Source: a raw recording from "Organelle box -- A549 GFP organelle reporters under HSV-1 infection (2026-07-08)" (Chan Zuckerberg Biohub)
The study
Live human lung adenocarcinoma A549 cells, each well carrying one GFP-tagged organelle marker (SEC61B, TOMM20, TOMM70, PEX3 or ATP1B3), are filmed uninfected or with mCherry-tagged herpes simplex virus 1 (HSV-1) at MOI 3, on a spinning-disk confocal.

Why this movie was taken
It is one infected field of many in a systematic collection pairing organelle reporters with infection; it was not chosen for what it shows. For this marker there are 32 infected fields (wells B1, C1) and 18 uninfected (A1, D1). Top left: GFP-SEC61B, endoplasmic reticulum, maximum projection that may not span the full cell depth. Top right: label-free phase reconstructed from brightfield, one plane. Bottom left: virus mCherry, a signal that fills infected cells, one plane. Bottom right: Hoechst (DNA), one plane. Seven frames, at 0, 3, 6, 9, 12, 15 and 18 h after virus was added; 0.351 µm per pixel. Fluorescence is reduced in size, with gamma 0.7 and fixed contrast; the brightest parts can saturate. Bleaching, drift and focus are uncorrected. Cells can move, divide or detach unseen between frames.

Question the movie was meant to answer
Do the endoplasmic reticulum marker, cell shape, nuclear DNA stain and viral mCherry signal change over 18 h after virus addition, and if so when and in which cells?

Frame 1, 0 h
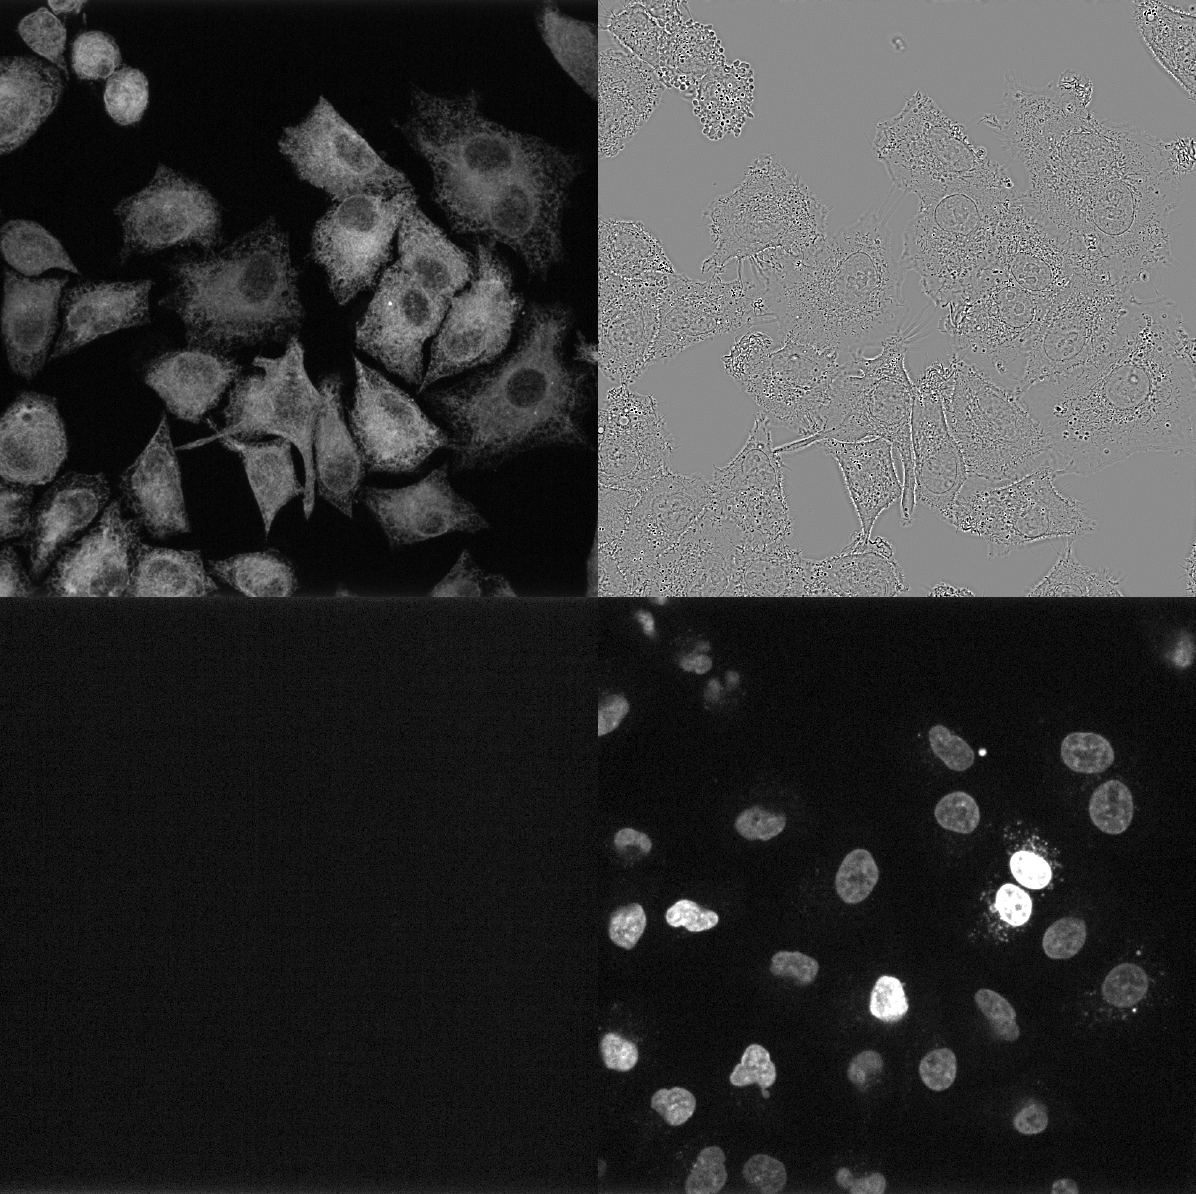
These A549 lung carcinoma cells are at the start of HSV-1 exposure and still look like an uninfected culture. GFP-SEC61B is a subunit of the translocon through which new secretory and membrane proteins enter the ER, so it maps that membrane system. Here the ER is packed around dark nuclei and thins into a lacy network at the margins of well-spread cells.

From other work, HSV-1 capsids travel to nuclear pores and release their DNA. Viral genes are then expressed in sequence, DNA replicates in the nucleus, glycoproteins are made at the ER, and capsids leave through the nuclear envelope, which is continuous with it. The experiment therefore asks whether ER, nuclei and cell shape change as viral expression rises.

Viral mCherry is at background everywhere, as expected before viral genes are expressed; incoming particles could be present but too faint to see. Most nuclei are smooth ovals with textured chromatin, and phase shows flat cells with thin processes reaching across gaps. Two neighbouring nuclei and one other stain far more strongly, probably from uneven Hoechst uptake or retention. A few rounded cells at one edge, with lobed or fragmented-looking DNA, were already dividing, poorly attached or dying, so later rounding alone will not prove infection.

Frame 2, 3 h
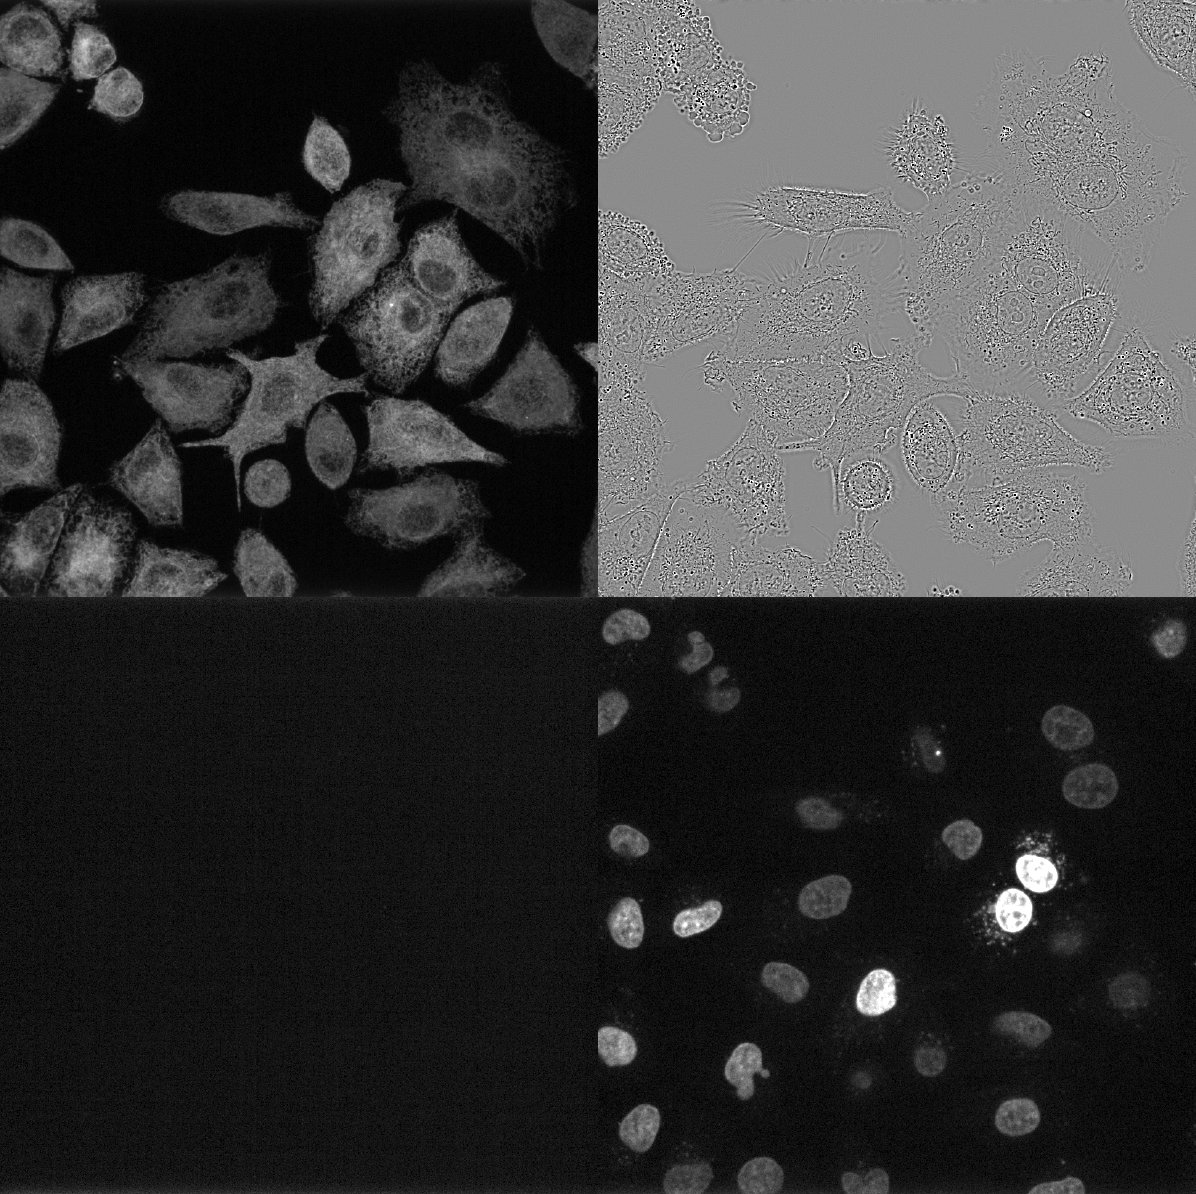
Several cells are pulling in their margins, before viral mCherry rises above background in any cell. A broad cell beside the strongly Hoechst-stained pair is now a smooth-edged lens, its neighbour has contracted into a compact triangle, and a tapered cell has become a ball. Phase shows fine spines around a shrunken cell in the upper field, probably retraction fibres left at old adhesions.

The ER follows these shapes: its lacy margin is lost where cells contract but persists in well-spread neighbours, so redistribution with the cell body explains this better than ER breakdown. Nuclei of contracted cells look faint, probably because they rose out of the single Hoechst plane.

Early viral effects on adhesion are possible, since fluorescent protein lags behind gene expression, but ordinary motility or handling stress could do the same. The rounded edge cells still have lobed DNA after 3 h, which makes mitosis less likely there.

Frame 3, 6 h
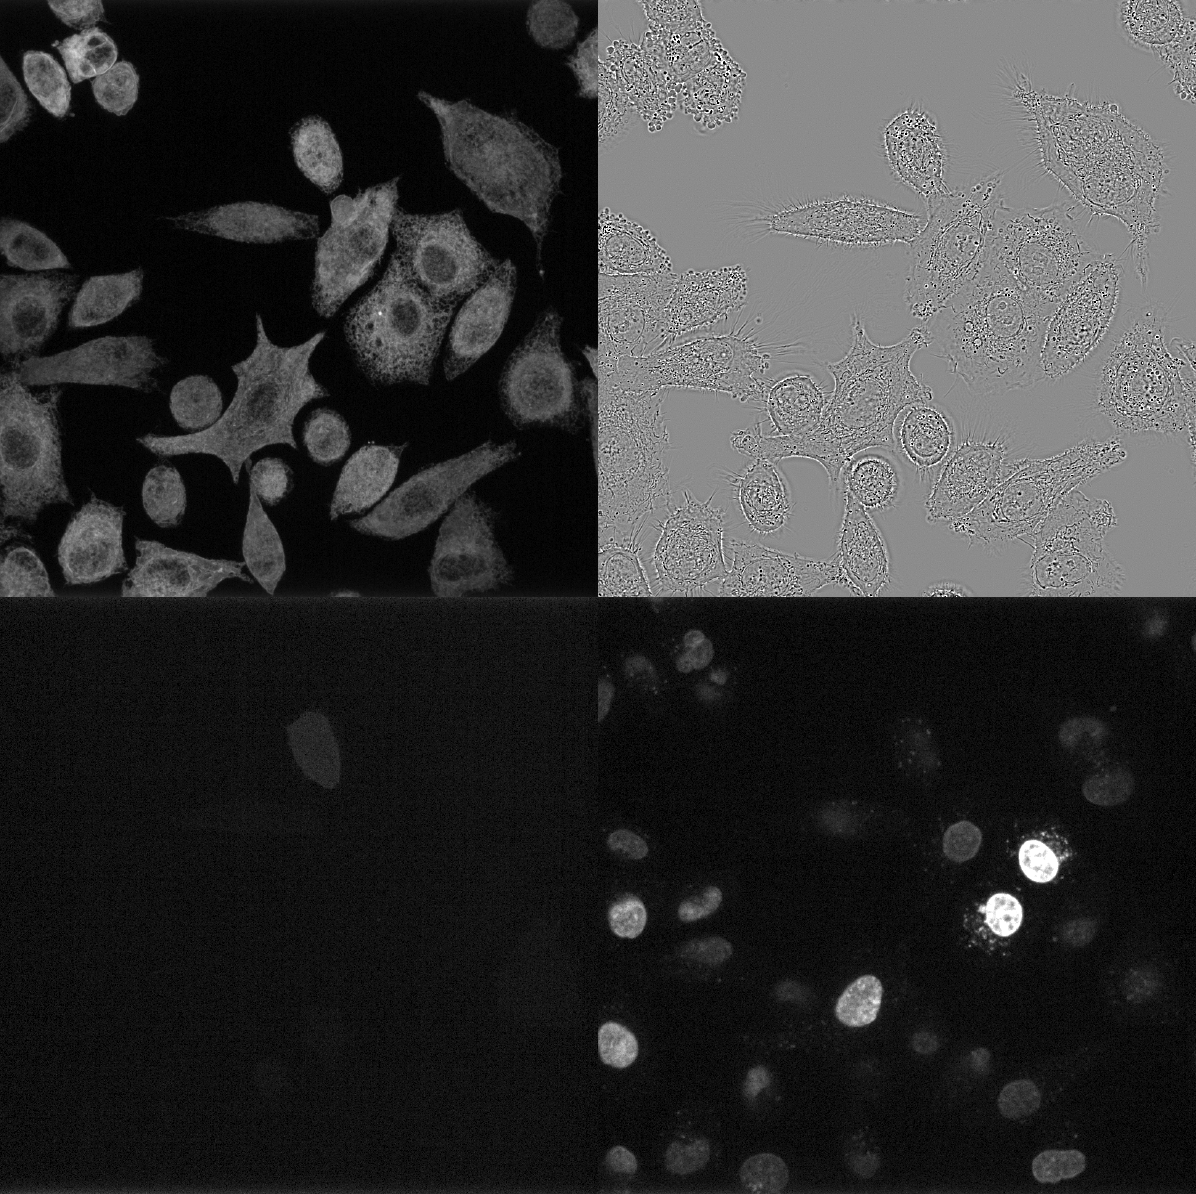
Viral gene expression has become detectable in one cell, the upper-field cell that had already shrunk and trailed fine spines at 3 h. Its weak mCherry fills the whole cell body, as expected for a diffusing reporter. Contraction therefore came before detectable reporter here, which strengthens the case for an early viral effect on adhesion without proving it. Four others are just above background: the tapered neighbour, the former triangle, which now has a rounded body, and two balls. All four are contracted, so the faint reporter is turning on in cells that had already drawn in.

Contraction has spread well beyond the mCherry-positive cells. Several spread or lens-shaped neighbours of the star-shaped cell are now balls or ovals, and the broad upper-right cell body containing two nuclei has drawn in, leaving spiny edges and a tail. The lens beside the strongly Hoechst-stained pair stays a lens. Dark contracted cells are probably infected but below detection; uninfected fields gain cell cover over the same 6 h, which makes general handling stress less likely.

GFP-SEC61B becomes compact as cells contract, while the strongly Hoechst-stained pair keeps a lacy, spread ER. Nuclei in contracted cells look dim, again probably from leaving the focal plane, so they do not show DNA loss.

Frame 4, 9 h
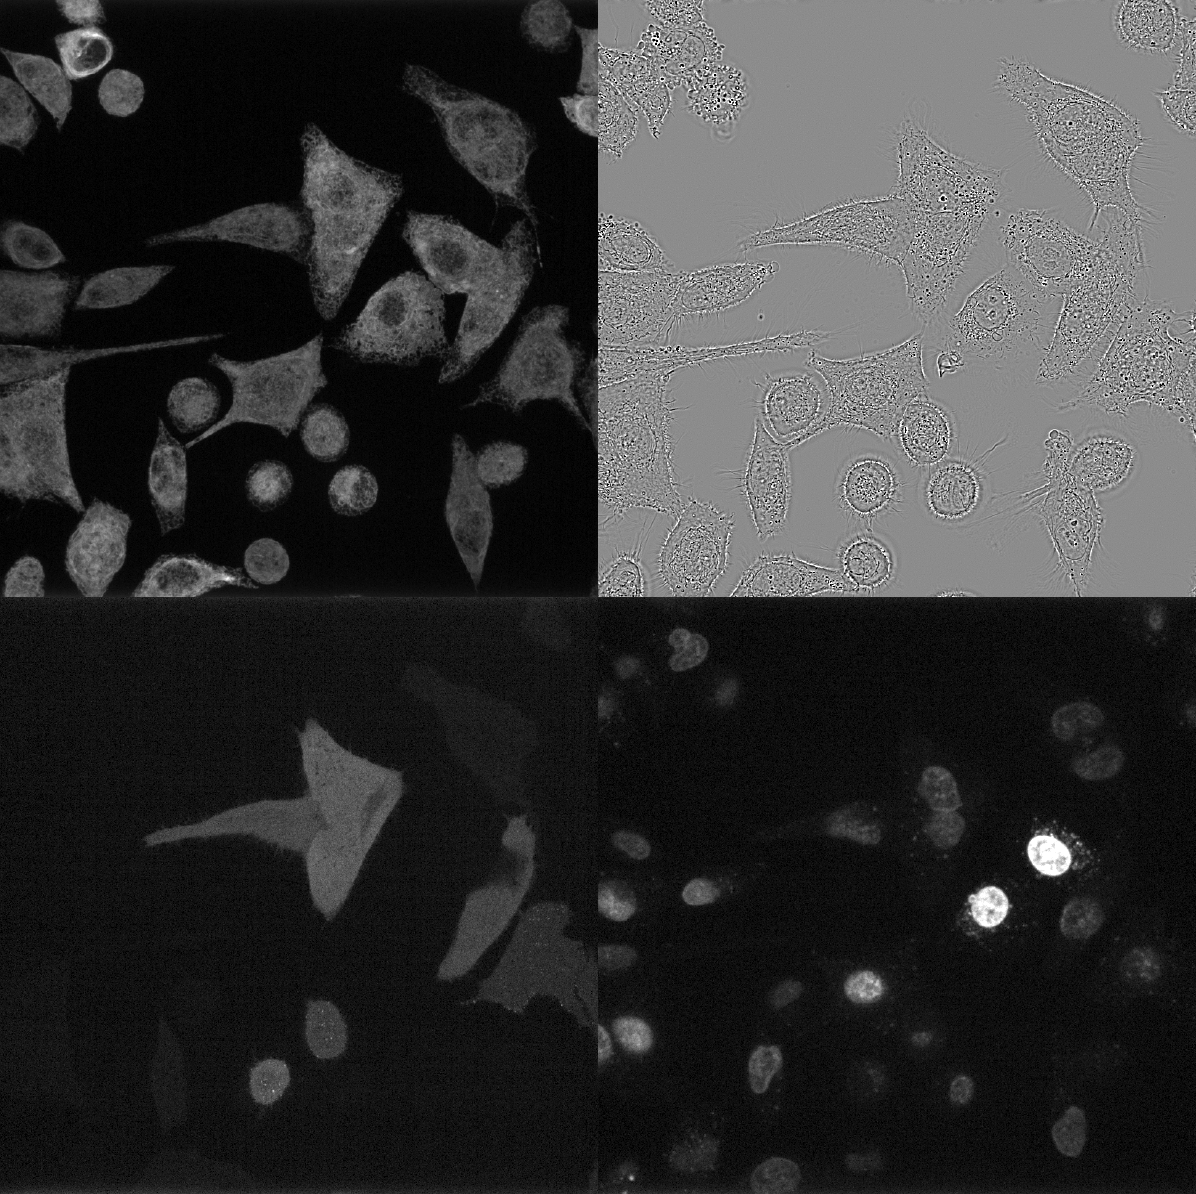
Viral gene expression has spread to a larger subset of cells: the first positive cell's two neighbours, two balls, the compact cell beside the strongly Hoechst-stained pair and the frilled cell at its right are now mCherry-positive. The binucleate upper-right cell and the large left-hand cell are faintly so. This supports the idea that some contracted cells were already infected, but several equally round balls remain dark or nearly so, so rounding and reporter are still only loosely linked.

Contraction is not a one-way path. The first positive cell no longer stands as a separate oval; it and the cell below form one broad angular body with two touching nuclei and nearly even mCherry. Fusion through viral glycoproteins could explain this, though close overlap could too. The compact cell has also re-extended.

GFP-SEC61B stays reticular in positive cells, with no consistent loss. In one nearly mCherry-negative ball the ER is crowded to one side by a dark space that holds the Hoechst-stained nucleus, so the cell has rounded around an off-centre nucleus rather than filled with vacuoles. The pair stays essentially mCherry-negative while drawing in and separating, and nuclei show no clear infection-linked change.

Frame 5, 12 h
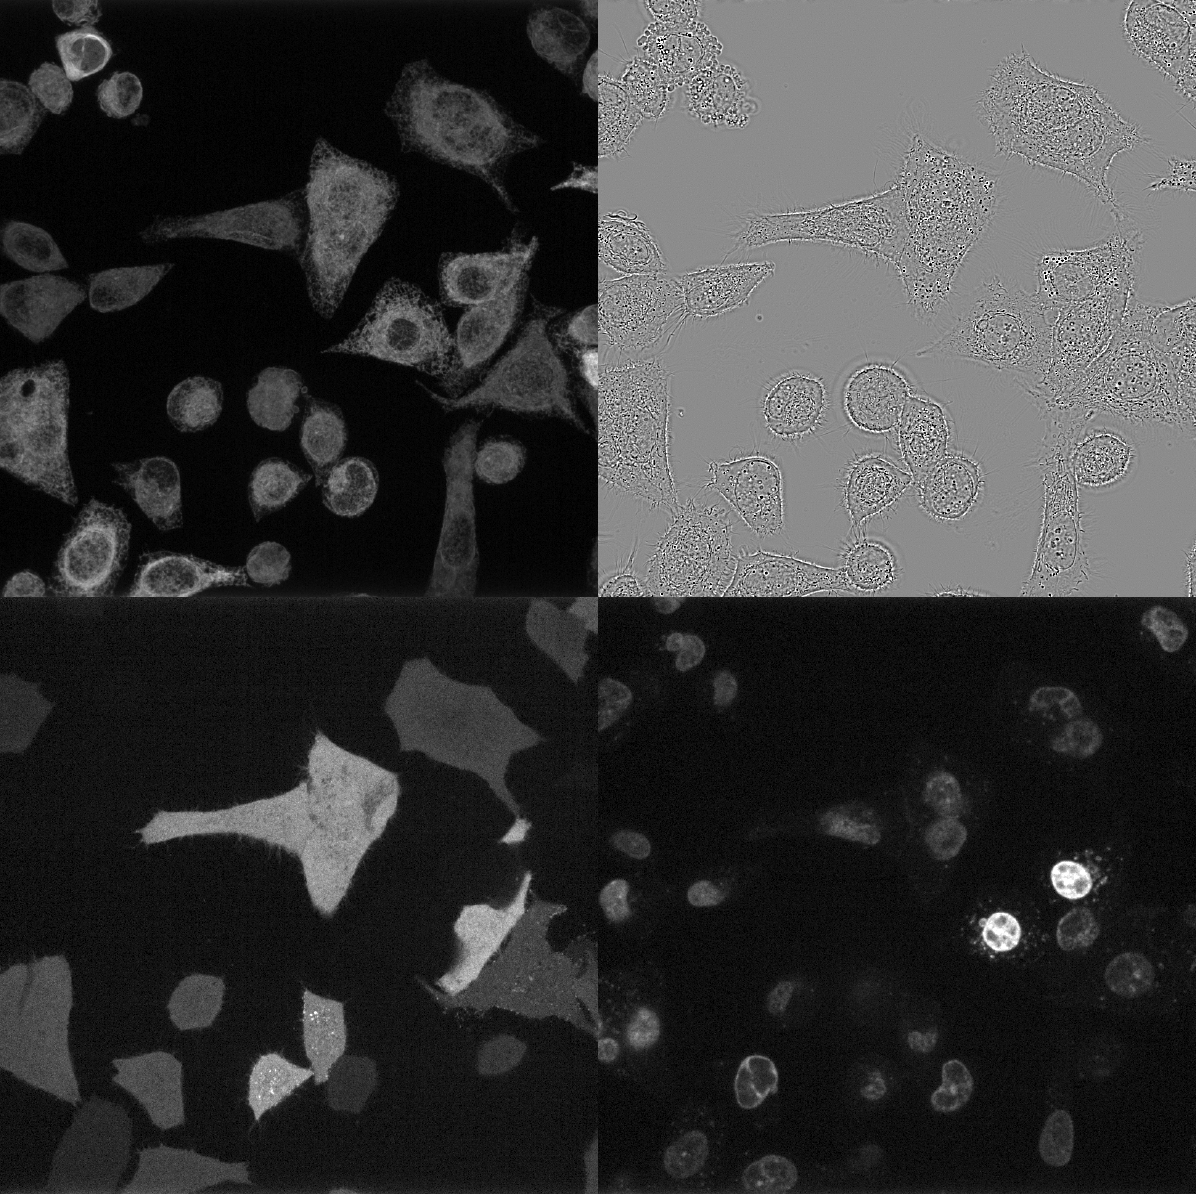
Viral gene expression now extends through most of the field, covering about two thirds of the cell area against about a quarter at 9 h. The earliest positive cells, the binucleate upper-right cell and the large left-hand cell have brightened, and several balls have joined them, though the strongly Hoechst-stained pair stays at or barely above background.

Shape and reporter remain loosely linked. The star-shaped cell appears to have collapsed into a large, blebbed ball about 20 µm across, without detectable mCherry; rounding for division or death would also look like this. The two positive balls have become angular again as their signal rose. Their mCherry puncta are also brighter, perhaps reporter held in endosomes or aggregates.

Nuclear remodelling has begun in a few cells. A small angular cell near the large left-hand cell has a nucleus about half again as large in section as at 9 h, with Hoechst in a continuous rim and a darker interior. The ball with the off-centre nucleus shows a similar rim while its mCherry is still weak. In other work, expanding HSV-1 replication compartments push chromatin to the nuclear edge and nuclei enlarge (PMC6832731). The pair also has dark nuclear voids but no such rim, so those could be early infection or ordinary chromatin texture.

GFP-SEC61B still outlines a reticular ER. Its sharp step between the tapered cell and the two-nucleus body argues against complete mixing there, despite similar mCherry.

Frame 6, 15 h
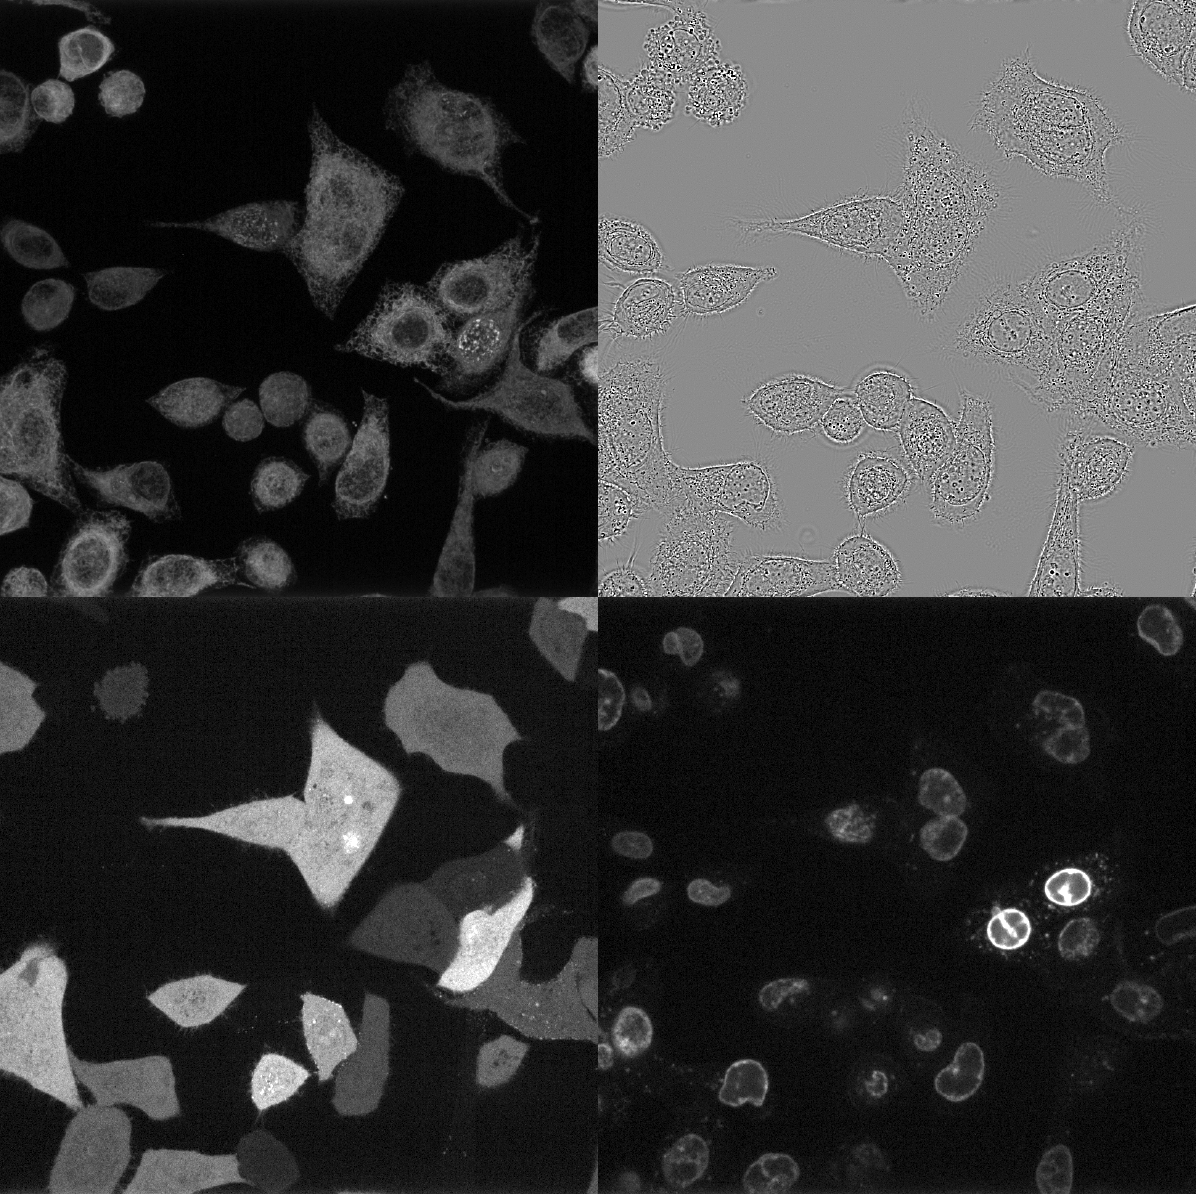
Nuclear remodelling is now widespread: Hoechst forms a rim around a darker interior in about half of the measurable nuclei, up from a few at 12 h and well above uninfected fields at this time. This fits viral replication compartments displacing chromatin. The strongly Hoechst-stained pair shares the pattern, with DNA at the rim and a bar across a dark interior, and has turned weakly mCherry-positive.

Viral product and ER membrane also collect at some nuclei. The two-nucleus body has gained an intense mCherry patch over each nucleus, about 8 and 29 µm² in area, perhaps reporter concentrated in viral compartments or aggregates. GFP-SEC61B forms bright puncta over the nuclei of the compact and tapered cells, with a few fine specks over the binucleate cell's upper nucleus, while most other cells keep a reticular ER. Herpesvirus budding through the nuclear envelope can fold its inner membrane, strikingly so in a Us3-deletion HSV-1 (PMC4306828). Such folding could explain the puncta, though in a projection they could lie above or below the nucleus.

Several balls have spread again: one is now a bright spindle, and the ball with the large indented nucleus has elongated. Where the star-shaped cell became one large ball there are now two, about 18 and 14 µm across and without clear mCherry. An unequal division or a split dying cell would fit, though a neighbour could have moved in. Some left-hand cells also remain negative, one of which has rounded.

